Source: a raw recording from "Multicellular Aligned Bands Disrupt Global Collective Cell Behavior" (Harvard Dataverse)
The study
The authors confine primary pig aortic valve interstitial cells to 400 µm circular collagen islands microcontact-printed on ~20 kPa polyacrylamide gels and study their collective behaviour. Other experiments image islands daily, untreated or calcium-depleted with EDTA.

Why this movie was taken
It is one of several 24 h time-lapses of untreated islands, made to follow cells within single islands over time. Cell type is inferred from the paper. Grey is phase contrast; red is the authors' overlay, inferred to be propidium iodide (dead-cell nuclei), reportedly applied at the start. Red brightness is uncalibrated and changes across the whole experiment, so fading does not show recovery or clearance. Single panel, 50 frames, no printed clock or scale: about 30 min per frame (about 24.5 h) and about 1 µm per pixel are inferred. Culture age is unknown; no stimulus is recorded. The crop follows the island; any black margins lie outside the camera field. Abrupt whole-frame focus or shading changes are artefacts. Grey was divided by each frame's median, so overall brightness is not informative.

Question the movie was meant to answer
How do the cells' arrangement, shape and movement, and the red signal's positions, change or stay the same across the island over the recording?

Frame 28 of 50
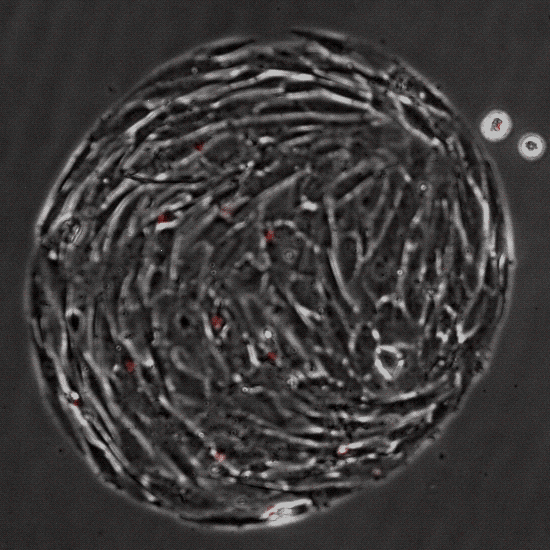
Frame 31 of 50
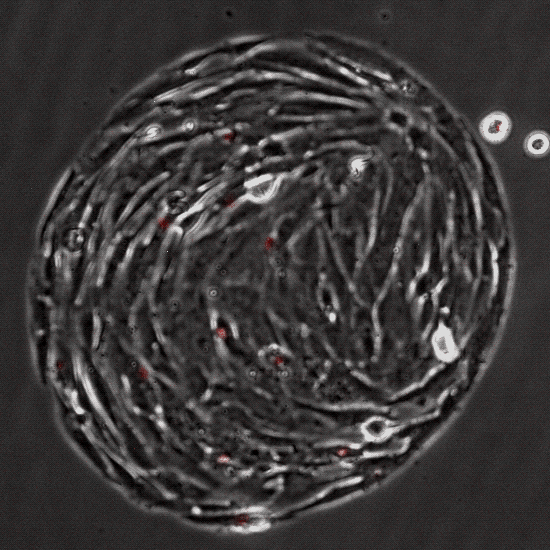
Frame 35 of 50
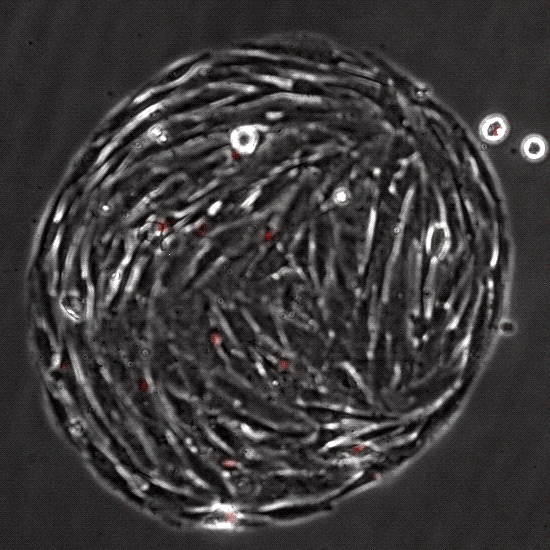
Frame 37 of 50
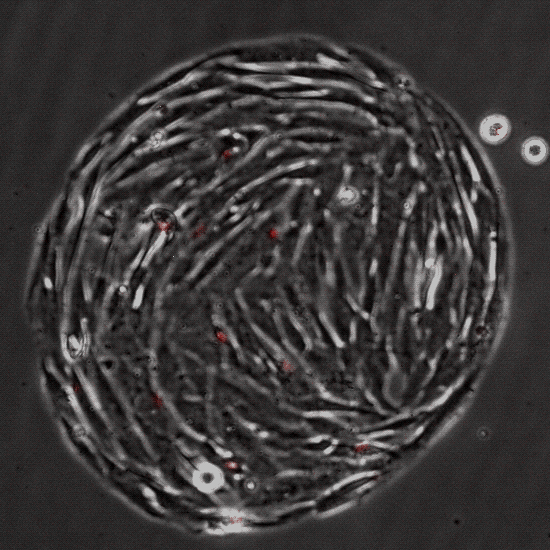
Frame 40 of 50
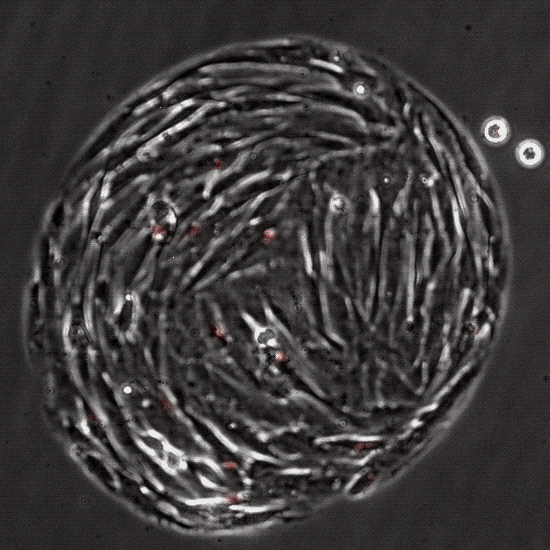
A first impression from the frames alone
A thin dark thread lands on the layer, is coiled into a ring within about an hour, and is then hauled past a dead nucleus that stays put. Seen: a thin phase-dark line crosses the upper-left interior at frame 28, is a curved piece at frame 29 and a closed dark loop by frame 30. The loop persists to frame 50, changing outline (wide at 40-41, crumpled at 44-45, round again at 47-50). On the stated scale the line is roughly 70 µm long and the loop roughly 25 µm across, so one turn of the same thread would fit. From about frame 41 to 50 the loop travels roughly 60-80 µm down the local spindle axis, while the labelled nucleus it first touched barely moves. The notes do not mention it. Inference: a fibre from the medium, or a detached matrix or cell strand, is gripped and coiled by living cells and carried on their upper surface, while the corpse is anchored at another depth. That would make it an accidental probe of dorsal traction and would show that dead nuclei under-report the motion of living cells.

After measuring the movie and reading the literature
Stray thread apparently coiled into a ring
In one movie, a dark thread about 85 µm long appeared on a sheet of cells presumed to be pig heart-valve cells, seemed to become a ring about 25 µm across within an hour, and the ring then moved back and forth for ten hours while a nearby dead nucleus stayed put.

The claim rests on one event in one island, and the decisive tests cannot be run on this file: nothing labels the thread or the cell carrying it, frames are about 30 min apart, and a single phase-contrast plane gives no depth.

What is seen is a dark line about 85 px long at frame 28, crossing the diagonal spindles and absent along that path in the in-focus frames 26 and 27. A 50 px curve follows at 29 and an open hoop at 30, then a tangle, a double loop, a crumpled or edge-on form at 44-45 and a round ring about 26 px across by eye at 46-50. Line and ring are similarly thin, near the resolution limit, and one turn of the ring would need about 82 px.

Several measurements count against certainty. The 83-px line is darker than the random and snapped comparison paths, but an exhaustive search at 40-52 px finds intercellular gaps just as dark in the same and neighbouring frames. The automated circle fit gave 44-63 px instead of about 82. That the line and ring are one object is therefore an inference from shape and succession, which I put at about 60% together with cell-driven winding.

The ring moved about 59 px by frame 36, back about 35 by 38, and about 63 from 41 to 50 by hand marking, while the adjacent labelled nucleus moved 1.5 px against off-island debris. Automatic tracking reproduced only 5 of 20 hand steps, since the shape changes. Synchrony with neighbouring cells is neither shown nor excluded: the correlation is 0.33 (p=0.09), some nearby patch matched in 7 of 12 large steps, and the tracker passed its moving control in 15 of 22 steps. Labelled nuclei are not all still: 1 of 8 travelled 63.5 px.

Cropping and per-frame grey scaling could not produce a line and ring that move relative to debris and persist to the end. The refocus precedes the line by two frames. Half-hour sampling could, however, join two unrelated objects, and single-plane projection hides whether the ring is on or in a cell.

No line-to-ring event was seen in the other two independent islands, though a faint one could be missed. The record is silent and the paper could not be opened. The nearest work opened shows a macrophage winding a 139 µm nanowire into a spiral in about 46 min. Only the setting, presumed valve interstitial cells in an aligned layer, might be new, and a contaminating macrophage is not excluded. This is probably contamination handled in a known way.

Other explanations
(1) The line is a cell edge or intercellular gap and the ring is a different object (engulfed body, vacuole or rounding-cell rim): about 22%. For: equally dark 40-52 px gaps, 30-min gaps, and a second ring without a parent thread. Against: by eye the line crosses the spindles, appears abruptly, and is followed by a curve and an open-ended hoop.
(2) Passive coiling (intrinsic curl, settling or flow), then carriage by cells: about 13%. For: coarse sampling. Against, weakly: continued opening and crumpling for hours.
(3) Focus or display artefact: under 3%. Refocus is at 25-26, the line appears at 28, the ring persists to 50.
(4) Stage or medium drift: under 2%. Off-island debris has no matching displacement.
Carried with the surrounding layer: not shown and not excluded. The average neighbour motion is small and not significantly correlated, but in 7 of 12 large steps at least one nearby patch moved similarly; with about 19 patches per step, some matches are expected by chance and no null was run. Dorsal traction and a different depth for the nucleus: not testable here.

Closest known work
PMC12998087 (opened), nearest: time-lapse phase contrast of a rat alveolar macrophage bending a 139 µm silver nanowire into an arc and a spiral about 20 µm across in about 46 min, with later expansion and recompression. Same: apparent arc-to-coil sequence, size, timescale and later shape changes. Differs: professional phagocyte, known wire, 1-min sampling. Left as possibly new: only the setting, a layer presumed to be valve interstitial cells, with one event, an unknown thread and an unidentified carrier.
PMC10497540 (opened at passages): cell protrusions coil around suspended fibres; the cell coils, not the fibre.
PMC5299216 (abstract only): bead transport on fibroblast lamellipodia.
PMC7373612 (abstract only): myofibroblast phagocytosis, no fibres.

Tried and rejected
Darkness as proof of a thread: rejected, since 40-52 px gaps are as dark. Automated circle fit: gave 44-63 px circumference and was set aside as locked onto inner texture. Minimal-path arcs at frames 46 and 49 strayed. Co-motion with neighbours: not significant with narrow or wide search, using a tracker that passed its moving control in only 15 of 22 steps. Automatic loop tracking: 5 of 20 steps agreed with hand marks. Stage drift and refocus: rejected. Dead nuclei as stationary in general: 1 of 8 moved 63.5 px. 16-1 as an independent island: rejected.

